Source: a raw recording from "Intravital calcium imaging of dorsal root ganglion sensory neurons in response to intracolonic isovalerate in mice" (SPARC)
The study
The authors image sensory neurons in the intact L6 dorsal root ganglion, exposed by laminectomy, in live isoflurane-anaesthetised NaV1.8-GCaMP6s mice with the spine held in a stereotactic frame. Isovalerate (200 µM) is given into the colon through a rectal catheter. Some mice receive alosetron, a 5-HT3 receptor antagonist, 10 minutes earlier.

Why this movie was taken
It is one of many recordings from males and females, with or without alosetron, made to compare neuronal activity at baseline and after isovalerate. This mouse is in the isovalerate enema group, without alosetron. Grey is GCaMP6s in NaV1.8 neurons (brighter when calcium rises). Confocal, 387 frames about 1 s apart, 0 to about 392 s; 1.66 µm per pixel, field about 850 µm wide. Lightly smoothed, gamma 0.7, one contrast for the whole movie, set separately from other movies. Movement is not corrected, so shifts in position or focus can alter brightness. The enema time and the protocol step covered are not recorded; the recording was not chosen for what it shows and may be uneventful.

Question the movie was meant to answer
Does calcium activity in the ganglion's neurons change during the recording, and if so in which cells and when?

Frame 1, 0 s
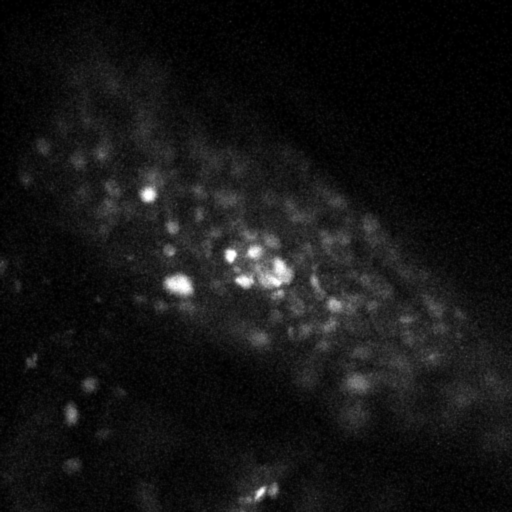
The L6 dorsal root ganglion houses the cell bodies of sensory neurons, each sending one axon branch to the periphery, including the colon, and another to the spinal cord. GCaMP6s sits in NaV1.8 neurons, mostly nociceptors, and brightens when spikes open voltage-gated calcium channels and calcium enters the soma. Isovalerate, a bacterial short-chain fatty acid, is known from other work to stimulate enterochromaffin cells through the receptor Olfr558 (PMC13257258); the serotonin they release can excite colonic afferents through 5-HT3 receptors. No alosetron blocks that route here, so the experiment asks whether particular somata start firing. Fewer than 10% of L6 neurons are thought to supply the colorectum (PMC6513768).

At the start, most labelled neurons are dim, rounded somata, about 16–22 µm across where they can be measured, spread along an oblique band of ganglion, consistent with low resting calcium. A few stand out: a central cluster, an isolated round cell, and a larger bright body nearby that may be one big neuron or two overlapping ones. These could be spontaneously active, express more sensor, hold high calcium because they are stressed or damaged by the exposure, or simply lie in better focus. One frame cannot separate these possibilities; a transient that rises and decays within a cell would indicate activity.

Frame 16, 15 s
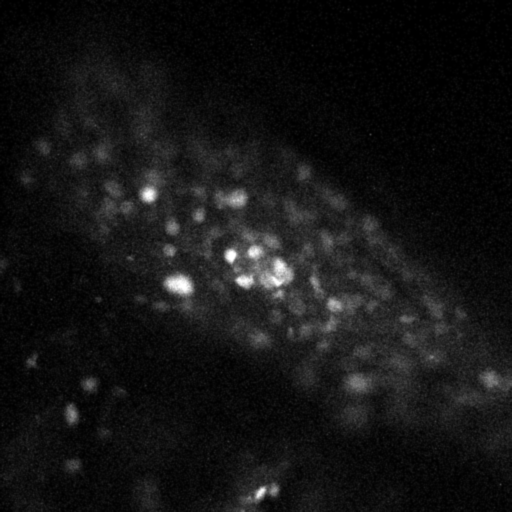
A small, scattered set of neurons has now begun to signal. Between 12 and 15 s, calcium rises in an adjoining pair of somata above the central cluster, in a smaller neuron beside them, in one at the ganglion's edge, and faintly in another below the isolated bright cell. Their neighbours keep their brightness and position, so a focus shift is unlikely; short bursts of spikes opening somatic calcium channels are the probable cause. A neuron at the far end of the band behaves differently: it is brighter at 10 s, dimmer at 12 s and bright again at 15 s, which suggests repeated bursts.

Near-simultaneous onset in separated cells hints at a shared peripheral input, perhaps from the colon, but skin, muscle or bladder afferents could do the same, and the enema time is unknown. In the adjoining pair, coupling through satellite glia, known from other work, is also possible. The brightest somata stay steady, favouring high sensor levels or sustained calcium over bursting.

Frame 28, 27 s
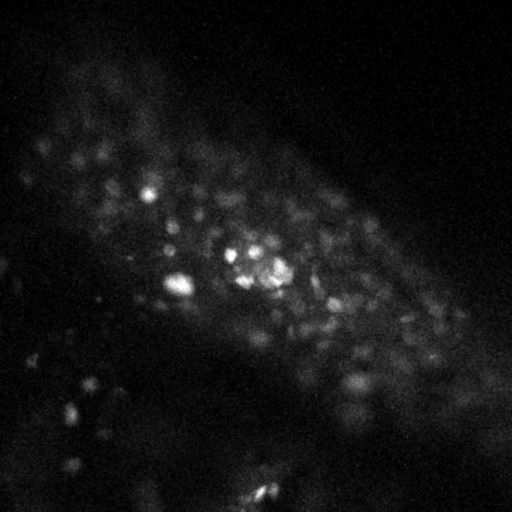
The burst is ending: the neurons that signalled at 15 s have returned towards rest, and no lasting activation followed. Calcium in the adjoining pair falls gradually from about 17 s to near baseline by about 26 s; the neuron at the ganglion's edge has mostly faded by 23 s, and the far-end neuron fades without an obvious new burst. A decay over several seconds fits firing that has stopped, with pumps and mitochondria clearing calcium and slow GCaMP6s unbinding prolonging the signal.

Not all the cells peaked together, although their rises began within about two seconds of one another. The neuron below the isolated bright cell peaks near 17 s and the small one beside the pair stays bright to about 19 s. Different burst lengths or thresholds under one stimulus, such as a gut or bladder contraction, explain this stagger at least as well as independent inputs. Two other cells near the edge start later, one briefly at 18–19 s and another at about 23 s, and more probably fired on their own. The central cluster stays steady throughout, which argues against a focus shift and again favours high sensor or sustained calcium.

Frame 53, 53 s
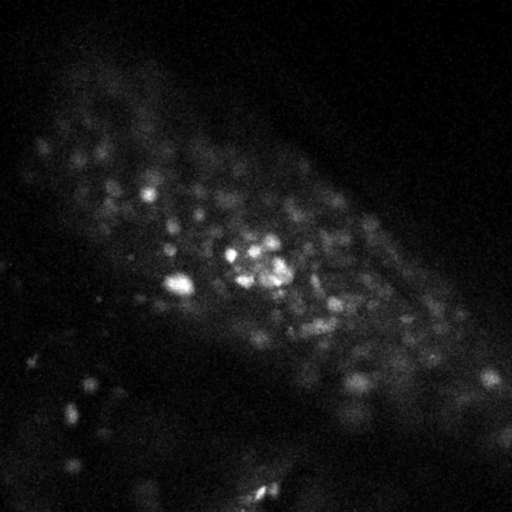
After a quiet interval, a second scattered group of neurons fires. Little happens from 31 to 49 s except in an upper member of the central cluster, where calcium jumps by about half at 37 s and clears by about 40 s, so at least one cluster cell fires spikes on top of a high resting signal. By 51–53 s calcium has risen in the far-end neuron that also flared at 10 and 15 s, in its fainter neighbour, in a soma bordering the central cluster, and in a short row of adjoining somata beyond the cluster.

Each cell rose within one or two seconds while most neighbours kept their brightness and position, which fits spike-driven calcium entry better than a focus shift. The far-end neuron has now fired near the time of both group episodes, but the bordering soma and the row were quiet at 15 s, so the two episodes draw on largely different neurons. Shared onset in separated somata again permits a common peripheral input, such as a colonic or bladder contraction, but coincident spontaneous firing is possible. Brief episodes separated by quiet look like intermittent activity; they neither show a sustained isovalerate response nor, without the enema time, rule one out.

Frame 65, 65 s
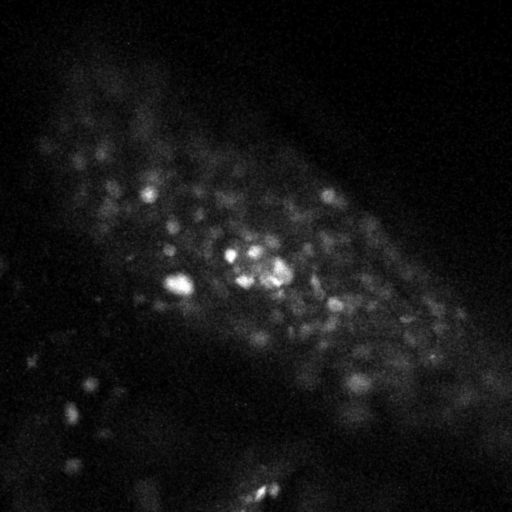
The second burst is subsiding, and one new neuron fires at the end. Calcium in the far-end neuron falls steadily from 53 s and is near background by about 59–61 s, its fainter neighbour fades too, and the row beyond the cluster dims by about 57–59 s, leaving separate weak somata. The soma bordering the cluster declines more slowly, perhaps because it fired longer or clears calcium less quickly. These gradual decays resemble those after the first episode, as expected once spiking stops and calcium is pumped out.

Between 63 and 65 s a neuron at the ganglion's edge brightens abruptly, while its neighbours and the central cluster hold steady, so spike-driven calcium entry is likelier than a focus shift. A neuron a little inside that edge may also have flared weakly near 61 s. Firing by largely single cells favours independent, spontaneous activity over a shared input here, though a weak stimulus reaching few afferents remains possible. No sustained recruitment has appeared.

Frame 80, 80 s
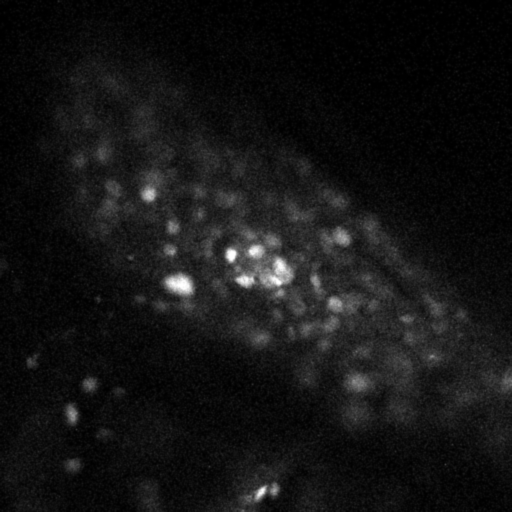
A few neurons fire in a third, small episode while earlier activity clears. The edge neuron active at 65 s stays bright at 67 s and is near rest by 70 s, a brief transient consistent with firing that stopped. By 73 s calcium has risen in a different neuron just inside that edge. It dims through 75–77 s and is bright again at 80 s, which suggests two separate bursts. A neuron at the ganglion's far end also brightens from about 73 s and remains raised, while blurred, probably deeper somata nearby brighten weakly.

One upper member of the central cluster brightens at 75 s and eases by 77–80 s as its companions hold steady. This supports spike-driven calcium entry in at least one cluster cell, on top of a high resting signal.

The loose grouping near 73 s permits a weak shared input, but the different durations and the repeat in one cell fit independent afferent firing at least as well. There is still no sustained, widespread recruitment.

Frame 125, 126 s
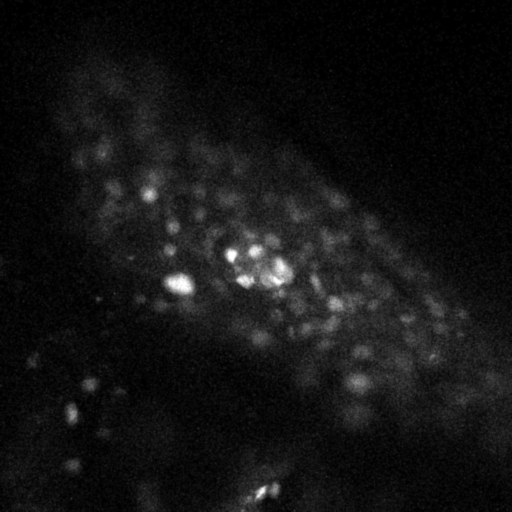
Most of the ganglion is quiet, while one neuron keeps firing on and off before falling silent. The cell just inside the ganglion's edge, already active at 73 and 80 s, peaks near 84 s, dims by 89 s, climbs to its strongest level so far at 102 s, then gives smaller peaks near 111 and 120 s before nearing rest at 126 s. Its neighbours and the central cluster hold steady, so repeated spike bursts, each topping up somatic calcium before it is fully cleared, explain this better than focus.

Two blurred, probably deeper somata in another part of the ganglion each rise and fall once, at about 82–88 s. Their coincidence with one peak of the repeat burster is not repeated at its later peaks, so it may be chance. The far-end neuron holds a plateau to about 81 s and is near rest by about 90 s. A small soma above the large blurred neuron looks slightly brighter at 126 s, possibly the start of weak activity.

Persistent bursting in a single cell favours intrinsic firing or ongoing input to one receptive field. Nothing here shows a ganglion-wide response to isovalerate.

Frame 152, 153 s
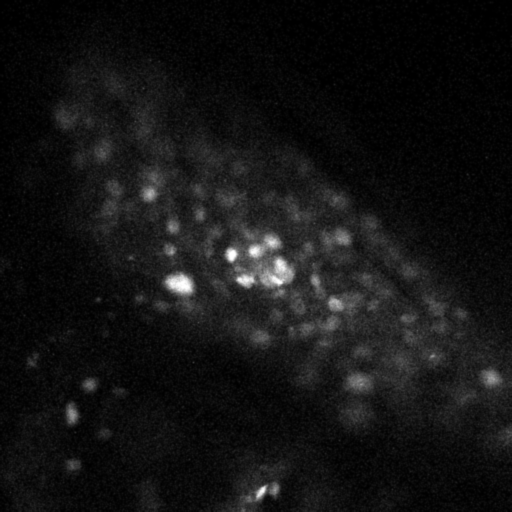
Several neurons fire one at a time, and then part of the 53 s group fires together again. The neuron just inside the ganglion's edge, the repeat burster, is bright at 130 s, near rest at 135 s, raised at 140 s, lower at 144 s and raised again from 146 s. Calcium entry with each burst and clearance between them fit this cycling, so its silence at 126 s was only a pause. Around it, the edge neuron that fired at 65 s flares at 130–135 s, an upper member of the central cluster roughly doubles its signal at 137–143 s, as it did at 75 s, and another edge cell flares at 144–149 s.

Between 151 and 153 s calcium then rises in the far-end neuron, in its fainter neighbour, in the soma bordering the central cluster and, more weakly, in a blurred soma at the opposite end. The first three fired together at 53 s; the row beyond the cluster, which joined them then, stays quiet. Most neighbours hold steady, arguing against a focus shift. The return of the same separated cells favours a shared input over chance, with the row perhaps needing a stronger one, but recruitment is still sparse.

The small soma above the large blurred neuron has dimmed by 135 s, so its slight brightening at 126 s was not sustained.

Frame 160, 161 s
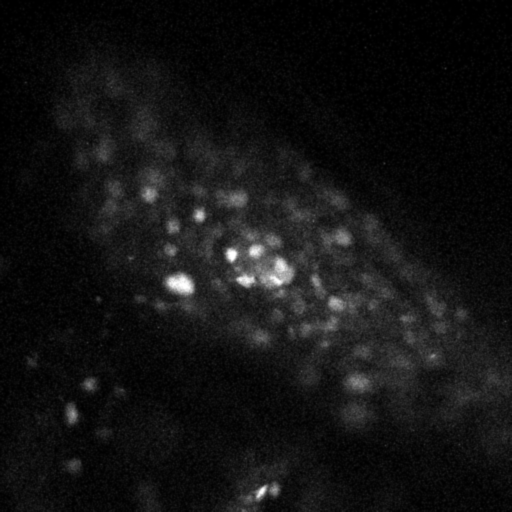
The episode at 153 s is ending, and as it clears the group that fired at 15 s starts again. Calcium in the far-end neuron falls steadily and is near background by about 158 s, the blurred soma at the opposite end fades, and the soma bordering the cluster dims mostly by 156–157 s while the cluster itself stays bright. This decay fits firing that stopped, with pumps clearing calcium.

Between 160 and 161 s, the adjoining somata above the central cluster, chiefly one of the two, the smaller neuron beside them and the neuron at the ganglion's edge brighten abruptly. Nearby cells hold position and brightness, so spike-driven calcium entry is likelier than a focus shift. These are the same cells that signalled together at 15 s. The edge neuron lies well away from the others, so contact or glial coupling between neighbours cannot easily explain the joint onset; a shared input, perhaps through overlapping receptive fields, is more likely. The neuron just inside the edge dims by 158–160 s and may be rising again. Recruitment remains sparse and cannot be tied to isovalerate.

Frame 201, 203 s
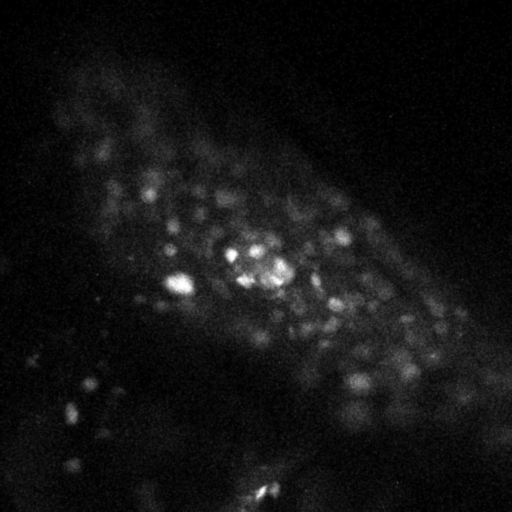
The group that fired at 15 s completes a second full burst, and activity then returns to single cells. By 162–163 s the small neuron, the adjoining pair and the edge neuron have been joined by the neuron below the isolated cell and by blurred somata toward both ends; all but the last were seen at 15–17 s in the same combination. Most peak by 163–166 s and clear within about ten seconds. This many separated cells starting within a few seconds, while their neighbours stay level, favours a common input over chance. A narrow soma beside the cluster follows at 166–167 s, reaching nearly three times its resting signal, and fades by 176 s.

Single cells come next: another neuron at the edge at 173–180 s, a far-end neuron with weak companions at 193–195 s, the upper member of the central cluster, which doubles at 196–200 s, and the narrow soma again, weakly, at 201 s. Brief spike trains followed by calcium clearance would explain these transients. By 203 s a neuron toward the far end has also brightened. The repeat burster is raised at 162–175 s, quiet at 183–191 s and raised again from 193 s, so its cycling continues separately.

No sustained recruitment attributable to isovalerate has appeared.

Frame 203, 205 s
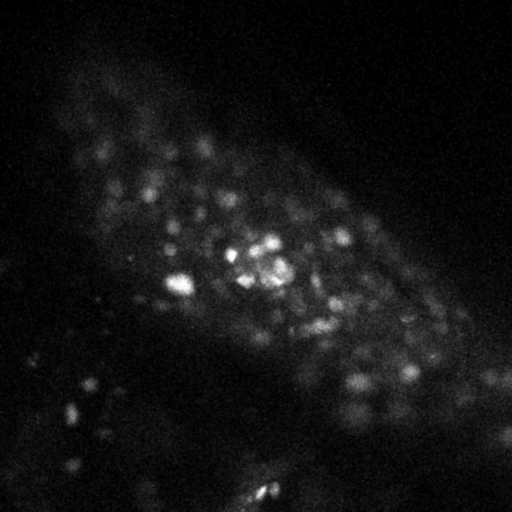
A scattered group of neurons fires almost together. A neuron near the large blurred somata started at about 202 s and climbs through 205 s. By 204 s calcium has risen in the soma bordering the central cluster, in a previously faint far-end soma, in one of the adjoining pair above the cluster and, more weakly, in somata toward the opposite end. At 205 s the row beyond the cluster joins, its separate somata merging into one bright strip, and the far-end neuron starts to rise. Most neighbours, including the bright cluster and the repeat burster, hold brightness and position, so spike-driven calcium entry is likelier than a focus shift.

The bordering soma, the far-end cells and the row are the group that fired at 53 s, and all but the row also fired at 153 s. Its return as a set, now with additional members, favours an intermittent shared input, perhaps a colonic or bladder contraction, over chance overlap; the row's roughly one-second lag could reflect higher thresholds or slower conduction, and its silence at 153 s would fit a weaker input then. A link to isovalerate remains untested.

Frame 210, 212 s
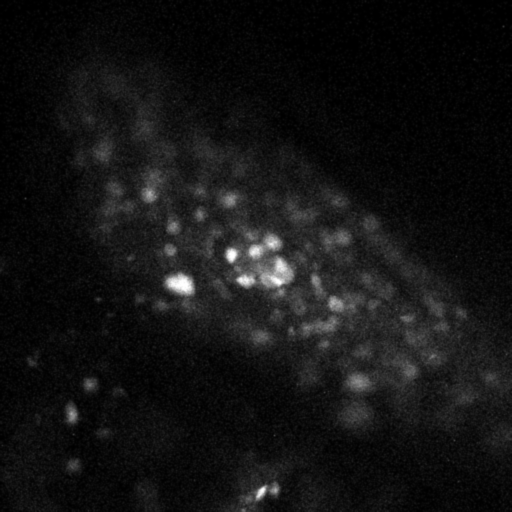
The shared burst is ending, and a few neurons join it late. Calcium in the far-end neuron peaks at about 207–208 s and has largely cleared by 211–212 s. The soma bordering the cluster dims from 209 s, while the neuron near the large blurred somata and those at the opposite end lose much of their signal by 211–212 s. The row beyond the cluster is separating into weak somata again. Similar decay in separated cells fits firing that stopped together, followed by calcium clearance.

The small neuron beside the adjoining pair brightens abruptly at 206–207 s and is almost at rest by 212 s. One member of the pair, the weaker one at 15 and 161 s, goes on rising to a peak at 209–210 s while its partner stays at rest, so the two can be driven separately and are unlikely to be tightly coupled. The neuron below the isolated cell also flares at 209–210 s. These late cells belong to the group of 15 and 161 s, so the two groups are not wholly separate; slower recruitment by the same input or a second input could explain their delay. The repeat burster holds to about 210 s, then dims, so its cycle seems separate.

The other cluster cells stay bright, arguing against defocus. Like the earlier episodes, this one is transient, with no sustained recruitment.

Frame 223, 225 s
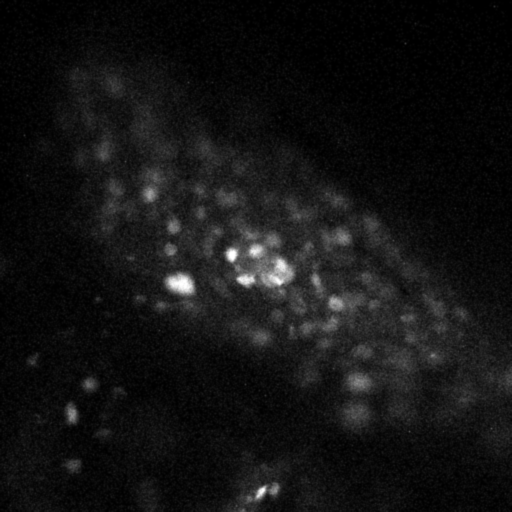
The shared burst has run its course, and most of the ganglion returns to low calcium with no second wave of recruitment. The soma on the upper border of the central cluster takes longest to clear, still bright at 212 s but fading steadily to a dim level by 219–225 s. The row beyond the cluster separates into weak somata by about 216 s, and the residual signal near the large blurred neurons and above the cluster falls too. The slow tail in the bordering soma, also seen after the 53 s episode, suggests longer firing or slower calcium clearance in that cell, which these frames cannot separate.

What appears to be the repeat burster just inside the edge is low through 216–221 s and modestly brighter again by 223–225 s, probably a new burst. Its restart while the other cells stay quiet supports a rhythm of its own. The remaining cluster cells hold steady, so defocus is unlikely, and their high signal still cannot be read as firing. No lasting response to isovalerate is evident.

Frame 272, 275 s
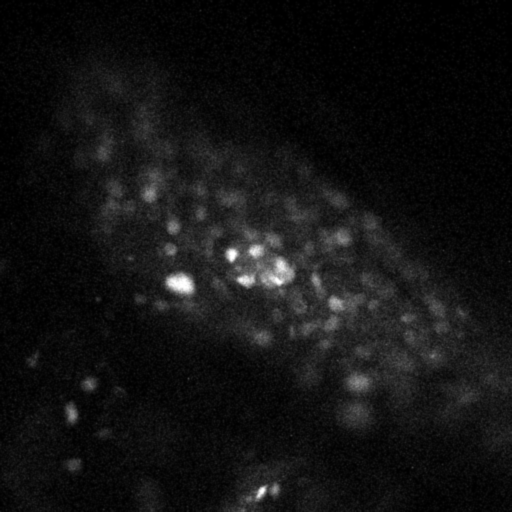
Sparse single-cell firing gives way to a small return of each recurring group. At 227–231 s a bright soma beyond the cluster and the upper cluster member both flare, and a blurred soma toward one end is raised at 225–233 s. At 234 s the small neuron beside the adjoining pair fires while both members of the pair stay at rest, further evidence that they share some inputs but are not tightly coupled. The edge neuron that fired at 65 and 131 s is bright at 242–246 s.

At 254–257 s the soma bordering the cluster and a faint far-end soma rise together, with weak signals in the row and the far-end neuron: a small version of the 53 and 205 s episodes. At 266–271 s the neuron below the isolated cell, the other edge neuron, one of the pair, the small neuron and blurred somata rise within about three seconds, the set that fired at 15 and 161 s, although the pair and small neuron respond weakly. Reduced but recognisable returns fit a shared input of varying strength.

The repeat burster peaks near 234 and 246 s, falls low by 255–259 s and is strongly raised again at 266 s. The central cluster holds steady, so focus does not explain these events. No sustained recruitment by isovalerate is evident.

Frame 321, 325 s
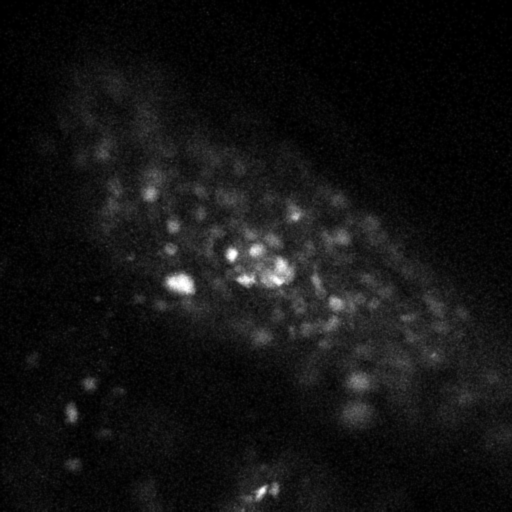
The ganglion stays mostly at low calcium, with scattered single-cell events and only weak, partial returns of the recurring groups. A soma between the isolated cell and the adjoining pair flares at 284–288 s. Two different neurons at the ganglion's edge fire in close succession, at 289–293 and 291–296 s; each has fired alone before. At 293–299 s the far-end neurons, the soma bordering the cluster and the small neuron beside the pair rise together, all modestly, and at 302–305 s the row beyond the cluster brightens strongly without them. The row and the bordering soma, joined at 53 and 205 s, can therefore fire apart, so they do not form one fixed unit.

The upper cluster member flares again at 311 s. Two overlapping somata lying between the cluster and the edge fire in turn: one is raised at about 305–313 s, and its smaller neighbour, which also flared at 297 s, is bright at 324–325 s. They lie on the opposite side of the cluster's upper border from the small neuron beside the adjoining pair, which is at rest at these times. The repeat burster is modestly raised at 275 s, mostly low from 297 to 317 s and somewhat brighter again by 321 s, so its bursts have become sparser or weaker.

The central cluster otherwise stays steady, arguing against defocus. No sustained response attributable to isovalerate has appeared.

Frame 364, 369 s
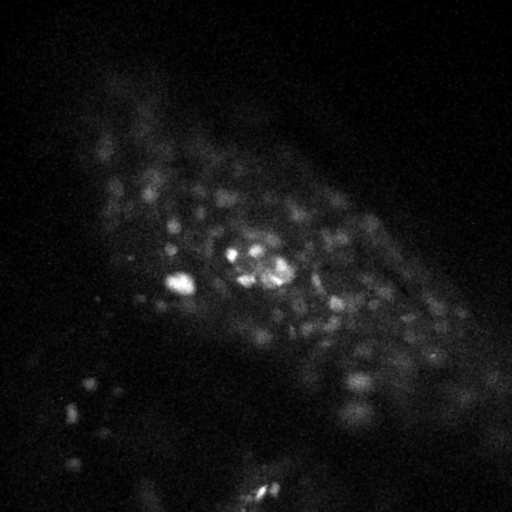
Firing falls to nearly its lowest level so far, with one cell still cycling weakly and no shared burst. The small soma between the cluster and the edge, bright at 325 s, fires once more at 328–329 s and is back near rest by 332–333 s, as after two short spike trains.

The repeat burster just inside the ganglion's edge is lower at 332 s, raised at 338–345 s, low at 349–351 s, raised again from 353 s with peaks near 355 and 360 s, and lower by 366–369 s. Its rhythm therefore persists, probably with smaller bursts than around 80–150 s, and its low signal before 325 s was not the end of its activity. A few other somata show only faint flickers, among them a blurred one near 335 s and a faint far-end one near 345 s.

The cluster stays bright and steady. Somata toward one end look fainter while a dark cleft near the edge sharpens, so a slight focus shift probably explains those changes. The groups that fired at 15, 53 and 205 s stay quiet. No sustained isovalerate response is evident.

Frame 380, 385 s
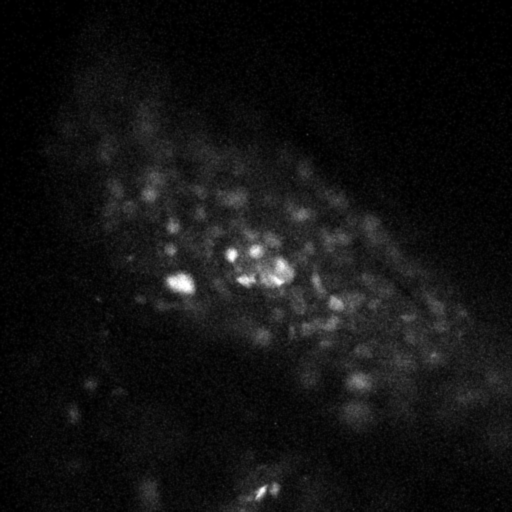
Activity stays sparse, with two brief transients and a possible start of group firing at the end. By 372 s calcium has risen in the far-end neuron; it is dimmer at 374 s and near rest by 377 s, as a short spike train followed by calcium clearance would produce. The upper member of the central cluster fires separately at about 375 s, its first transient since 311 s. The far-end neuron's companions at 53 and 205 s do not follow, so this was not a return of that group.

At 385 s a soma between the cluster and the edge is clearly raised after starting to rise at about 382–383 s. It is one of the two neighbours that fired in turn near 309 and 325 s, not the repeat burster, which is at most slightly raised. A soma at the ganglion's edge and one of the adjoining pair above the cluster also begin to brighten at 385 s. Weak shared firing is possible. Small round bodies outside the ganglion fade at about 375–381 s as haze broadens at the opposite end, so focus or tilt changes too, but a shift of that kind would not brighten isolated somata while their neighbours hold steady.

The rest of the central cluster holds steady, and no sustained isovalerate response is evident.

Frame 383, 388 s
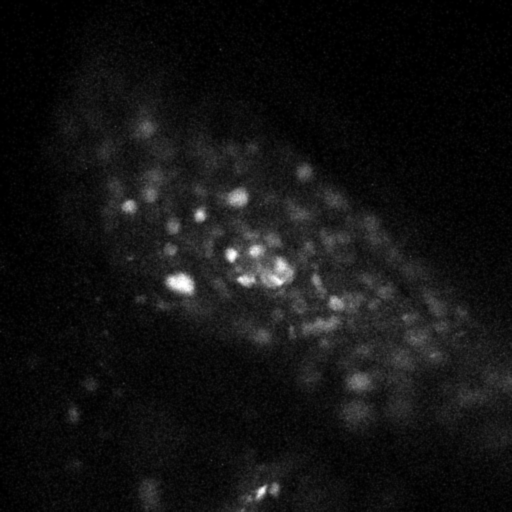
A scattered group of neurons fires nearly together, confirming that the weak brightening at 385 s was the start of real activity in some cells. Calcium climbs from 385 s in a neuron at the ganglion's edge, in one of the adjoining pair above the cluster and in the small soma below the isolated cell, all near their peaks by 387–388 s. The small neuron beside the pair rises last, becoming bright only at 388 s. Blurred somata toward both ends brighten weakly, and the row beyond the cluster joins at 385–387 s.

The central cluster and large bright body hold steady, so spike-driven calcium entry explains these rises better than focus. The pair, the small neuron, the edge cell and the soma below the isolated cell are the set that fired at 15 and 161 s and weakly at 266–271 s, which favours a recurring shared input, with the lag perhaps reflecting a higher threshold. The row belongs more to the 53 and 205 s group, so the two sets can be recruited together. The soma between the cluster and the edge, which rose before the others, instead dims from 386 s, so it is probably driven separately. With the enema time unknown, isovalerate cannot be identified as the trigger.

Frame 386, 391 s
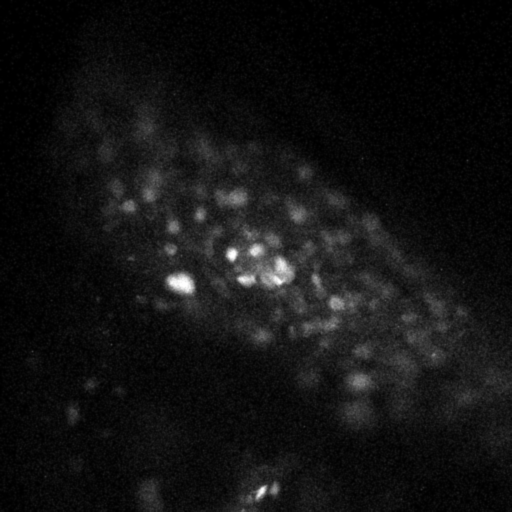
The last burst is already ending, while other neurons join late. Calcium falls from 389 to 391 s in the small neuron beside the adjoining pair, the edge neuron, the small soma below the isolated cell and a blurred end soma, as clearance after short spike trains would produce. As one member of the pair dims, its partner brightens to a peak at about 390 s. This lag, like the partner's firing alone at 209 s, argues against tight electrical coupling, but permits different thresholds, separate inputs or slower glial signalling.

Of the two overlapping somata between the cluster and the edge, the smaller brightens abruptly at 389 s and stays raised; its neighbour had led the burst at 383–385 s. Their different timing again points to two neurons that fire separately. The repeat burster shows only small fluctuations here and takes no clear part.

The central cluster and large bright body hold steady, so defocus is unlikely. The recorded activity is still sparse, recurring transients with no sustained recruitment; without the enema time, they cannot be attributed to isovalerate.

